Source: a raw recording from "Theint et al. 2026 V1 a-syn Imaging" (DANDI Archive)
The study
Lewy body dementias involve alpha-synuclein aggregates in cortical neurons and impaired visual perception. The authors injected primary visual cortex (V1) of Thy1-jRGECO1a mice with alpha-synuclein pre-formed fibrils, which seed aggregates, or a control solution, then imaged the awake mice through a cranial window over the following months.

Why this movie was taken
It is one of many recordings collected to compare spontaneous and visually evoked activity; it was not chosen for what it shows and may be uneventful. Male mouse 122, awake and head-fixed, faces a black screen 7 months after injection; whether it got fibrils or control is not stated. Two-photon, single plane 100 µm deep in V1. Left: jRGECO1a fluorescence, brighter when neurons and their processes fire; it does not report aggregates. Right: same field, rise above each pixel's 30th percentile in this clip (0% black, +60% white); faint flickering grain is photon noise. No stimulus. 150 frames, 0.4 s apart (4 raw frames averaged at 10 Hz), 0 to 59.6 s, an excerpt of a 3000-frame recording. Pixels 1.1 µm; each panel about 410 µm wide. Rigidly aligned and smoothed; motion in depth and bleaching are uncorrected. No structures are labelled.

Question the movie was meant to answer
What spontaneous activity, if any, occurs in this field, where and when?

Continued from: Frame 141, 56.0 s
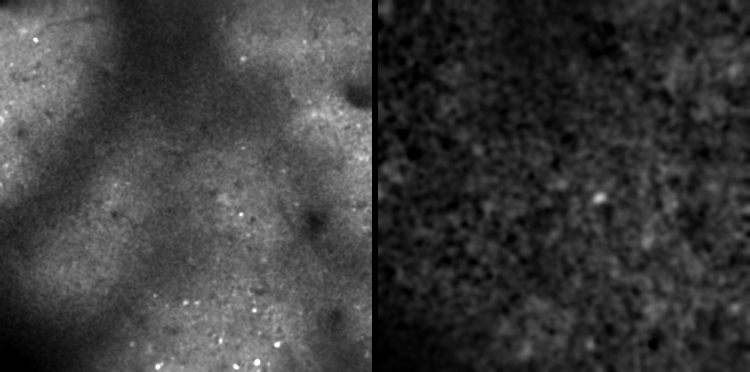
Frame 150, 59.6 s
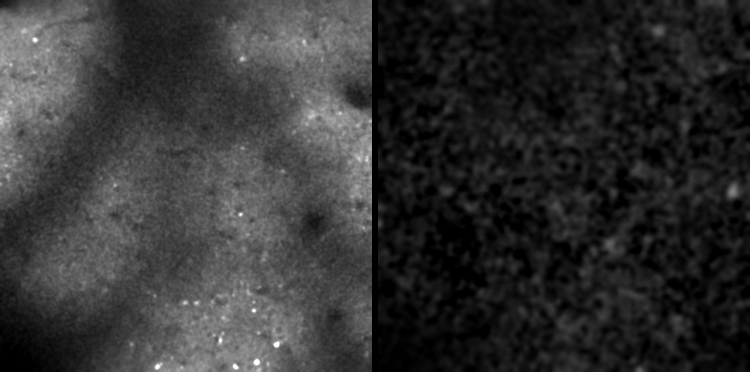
Several separated neurons brighten together, and then the shared neuropil signal moves toward the left as the cells fall silent. At 56.8 s the cell above and to the left of the punctum has been raised for three frames, joined by one to its left, one to its right, a lower pair and a cell at the right edge, over a broad neuropil rise. This could be near-synchronous firing driven by shared input. By 57.2 s most are gone and only faint remnants persist, as fast clearance allows once firing stops. At 57.6 s the left neuropil is 9 to 14% above baseline while the right is near zero, the reverse of 56.0 s. The fine structure shows no matching change, so input passing across the cortex, as near 43 s, is likelier than a tilt of the tissue.

At 58.0 to 58.4 s a soma just left of the clear punctum, in the central neuron's place, is raised in both fluorescence and activity map. It is gone by 59.2 s, compatible with a brief burst. The clip ends with few active somata and the neuropil about 5% above baseline. The right-edge spot at 59.6 s cannot be judged without its decay.

Over the minute, recurrent sparse firing is most secure in the central neuron, the left-hand neuron of 54.0 s and the upper left neuron of 31 and 35 s. The shared neuropil swings are probably mainly neuronal. None of this shows whether the cortex carries aggregates.

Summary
Superficial V1 excitatory neurons spike, calcium enters, and jRGECO1a brightens their somata and processes before calcium is cleared. In V1 of Thy1-jRGECO1a mice this signal halves in about 110 to 180 ms (PMC6181368), so 0.4 s frames can show abrupt endings. With no visual stimulus, firing here was sparse and passed between small sets of cells. Two neighbouring central spots were raised at 0 s, and several cells were active within a neuropil rise around 2 to 3 s. A central neuron, always in the same place, brightened again near 8.8, 14.4, 24.8, 28.8, 30.8, 32.4, 37.2, 47.2 and 58.4 s. An upper left neuron fired at 30.8 to 31.6 s and again at 34.8 to 36.8 s, the second time near a lower pair of spots. Another left-hand neuron flashed at 43.2 and 52.0 s, then gave the strongest transient, peaking at 54.0 s and fading by 55.6 s. Separated cells brightened together at 24.8 to 25.2 and 56.8 s.

The neuropil rose by about 10% across the field many times, including 16.0 to 17.2, 36.8 to 37.2 and 52.4 s, and dipped lowest at 18.0, 36.0 and 39.6 s. The rise from 42.0 to 44.4 s began on the right and ended on the left. The static puncta did not brighten and dim with these swings, so most were probably neuronal.

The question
The movie answers this largely. Spontaneous activity does occur: brief somatic transients in a few scattered neurons, three of which recur, best shown by the left-hand cell at 53.6 to 55.6 s, the upper left cell at 30.8 to 31.6 and 34.8 to 36.8 s, and the central neuron at 28.8, 32.4 to 33.2 and 37.2 to 37.6 s. Most one-frame spots are less certain.

Shared neuropil activity is probable. The abrupt falls, as at 17.6 and 37.6 s, are compatible with fast calcium clearance, and the fine structure of the tissue did not change with them. A clear depth shift is seen only from about 1.2 to 4.0 s, so the cells and neuropil rise there are less secure; a slight one may help near 25 s. Small depth movements elsewhere cannot be excluded. Vessel shadows hide part of the field. One minute without treatment identity cannot show whether aggregates alter this activity.

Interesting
1. The central neuron brightens repeatedly while its apparent partners change. It may be unusually excitable or receive input from several shifting ensembles. I am fairly sure it recurs, because outside 1 to 4 s the plane is much the same when it is bright as when it is silent, but unsure about its partners. Analyse the full recording with somata segmented, then compare co-activity with time-shuffled data.

2. Neuropil swings are shared across about 400 µm, yet at 42.0 to 44.4 s and 56.0 to 57.6 s the signal appears to pass from right to left within one to two seconds. Neuropil fluctuations in V1 are known to be coherent over at least 200 µm (PMC5519560). Sequential recruitment by recurrent or long-range input could do this. I am fairly sure of the order in these two events, but the lead of the right side was not significant over the whole minute. Record at full frame rate with running and pupil size, and add a calcium-insensitive structural fluorophore to exclude motion.

3. Static bright puncta are concentrated in the lower field and do not follow nearby activity. They could be sensor accumulated in lysosomes, which is known for jRGECO1a (PMC4846379), or lipofuscin, perhaps reflecting age or cellular stress. Their stability is clear, their identity is a guess, and they cannot be read as aggregates. Test with emission spectra, mice lacking the sensor, and lysosomal and phospho-alpha-synuclein staining of the same tissue.

